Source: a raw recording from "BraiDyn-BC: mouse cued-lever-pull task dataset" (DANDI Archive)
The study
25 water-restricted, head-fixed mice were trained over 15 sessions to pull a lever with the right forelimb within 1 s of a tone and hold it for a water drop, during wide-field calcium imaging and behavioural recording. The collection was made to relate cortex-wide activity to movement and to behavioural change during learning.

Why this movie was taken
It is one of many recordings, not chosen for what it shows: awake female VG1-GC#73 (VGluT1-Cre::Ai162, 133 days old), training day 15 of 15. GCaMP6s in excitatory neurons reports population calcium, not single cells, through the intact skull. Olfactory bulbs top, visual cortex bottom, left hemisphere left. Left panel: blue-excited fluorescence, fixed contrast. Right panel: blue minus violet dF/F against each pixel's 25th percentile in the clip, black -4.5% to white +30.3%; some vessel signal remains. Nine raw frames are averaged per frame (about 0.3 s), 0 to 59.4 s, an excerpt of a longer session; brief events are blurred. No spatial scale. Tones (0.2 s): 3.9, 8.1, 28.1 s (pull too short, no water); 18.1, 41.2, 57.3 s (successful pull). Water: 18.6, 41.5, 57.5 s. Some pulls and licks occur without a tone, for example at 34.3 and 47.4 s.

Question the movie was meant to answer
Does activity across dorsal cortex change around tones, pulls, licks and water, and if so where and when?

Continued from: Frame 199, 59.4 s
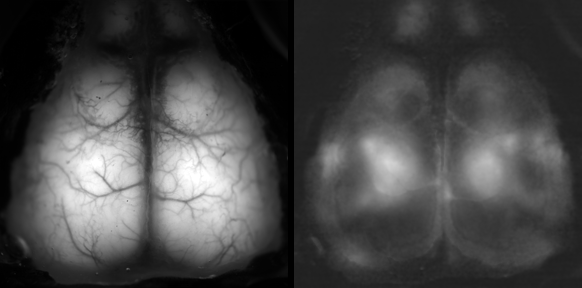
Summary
When excitatory cortical neurons fire, calcium enters and GCaMP6s brightens, so each region reports pooled activity. In this trained mouse, dorsal cortex moved repeatedly between a few mostly bilateral states.

Around tones and pulls, activity rose across both hemispheres, then concentrated in central somatosensory patches, probably trunk and limb cortex. Their calcium tracked recorded body movement closely over 2 s bins (correlation about 0.94; 0.85 without the rewarded bouts), visual cortex only weakly. A left bias fitting right-forelimb use appeared at times (19.8, 32.7, 58.2 s), but the right forelimb-area extension was as strong or stronger at others (4.8, 9.0, 28.8, 48.3 s). After unrewarded pulls, activity subsided within about 2 s of the tone (5.4, 9.6, 30.0 s). After the first two rewards it lasted about 3 s (to 21.6 and 45.0 s) while visual cortex was low, then ended at 22.2 s with the lever still held and at 45.3 s with a visual rebound; after the third it was still high at 59.4 s.

Similar responses without tones coincided with recorded pulls (11.4, 32.1, 34.5, 48.3, 53.4 s). In stiller periods, midline-posterior (30.9 s), frontal-barrel (1.8, 13.2, 33.9 s) and posterolateral (30.0, 50.7 s) patterns alternated.

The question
Yes, for movement; only partly for each cue. Activity changes around all six tones, mainly in bilateral central somatosensory cortex within about 0.3 to 1 s (8.7, 18.6, 28.8, 41.7, 58.2 s). The first tone instead coincided with a right posterior focus at 4.2 s, already rising at 3.6 s, with central patches peaking at 4.8 s. Untoned pulls gave the same pattern without water. Post-water activity lasts longer (19.8 to 21.6, 42.0 to 45.0, 59.4 s), but so do licking and body movement.

Tone, pull, lick and water effects cannot be separated on rewarded trials: they fall within about 0.5 s, and some rises precede the tone. A held lever alone does not sustain the response (22.8, 35.4 s). The midline sinus brightens with movement more than sideways motion can explain, so residual blood signal limits amplitude comparisons.

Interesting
1. Posterolateral patches, probably in visual cortex, appear as somatosensory activity fades (9.6, 30.0, 50.7 s), and visual cortex rebounds to about 15% at 45.3 s. This could be a post-movement or visual state. Confidence is low to moderate, since such patches also arise spontaneously. Align many movement offsets, compare with shuffled times, and repeat in darkness with retinotopic mapping.

2. Frontal and probable barrel areas rise together while central somatosensory cortex and olfactory bulbs fall (13.2, 33.9 s), mostly with little body movement. Once central activity is accounted for, bulbs and frontal-barrel areas are negatively related here (about -0.4 to -0.5) and in two other recordings of this mouse, at rest and early in training (-0.5 to -0.7). Whisking and breathing might switch these networks, but the cause is a guess. Record whisker video and respiration alongside imaging, and map the barrel field by whisker stimulation.

3. A right posterolateral focus exceeds the display ceiling at 4.2 s and decays over the next second, with a weaker mirror partner. A right-biased posterior focus also reaches the ceiling in a resting recording of this mouse, without tones or pulls, so a tone response is unlikely. Abnormal synchronous discharge is possible, but those reported are usually symmetric and anterolateral (PMC5604087). Measure event amplitude and width in unaveraged frames across sessions, with local field recordings and controlled visual stimuli.

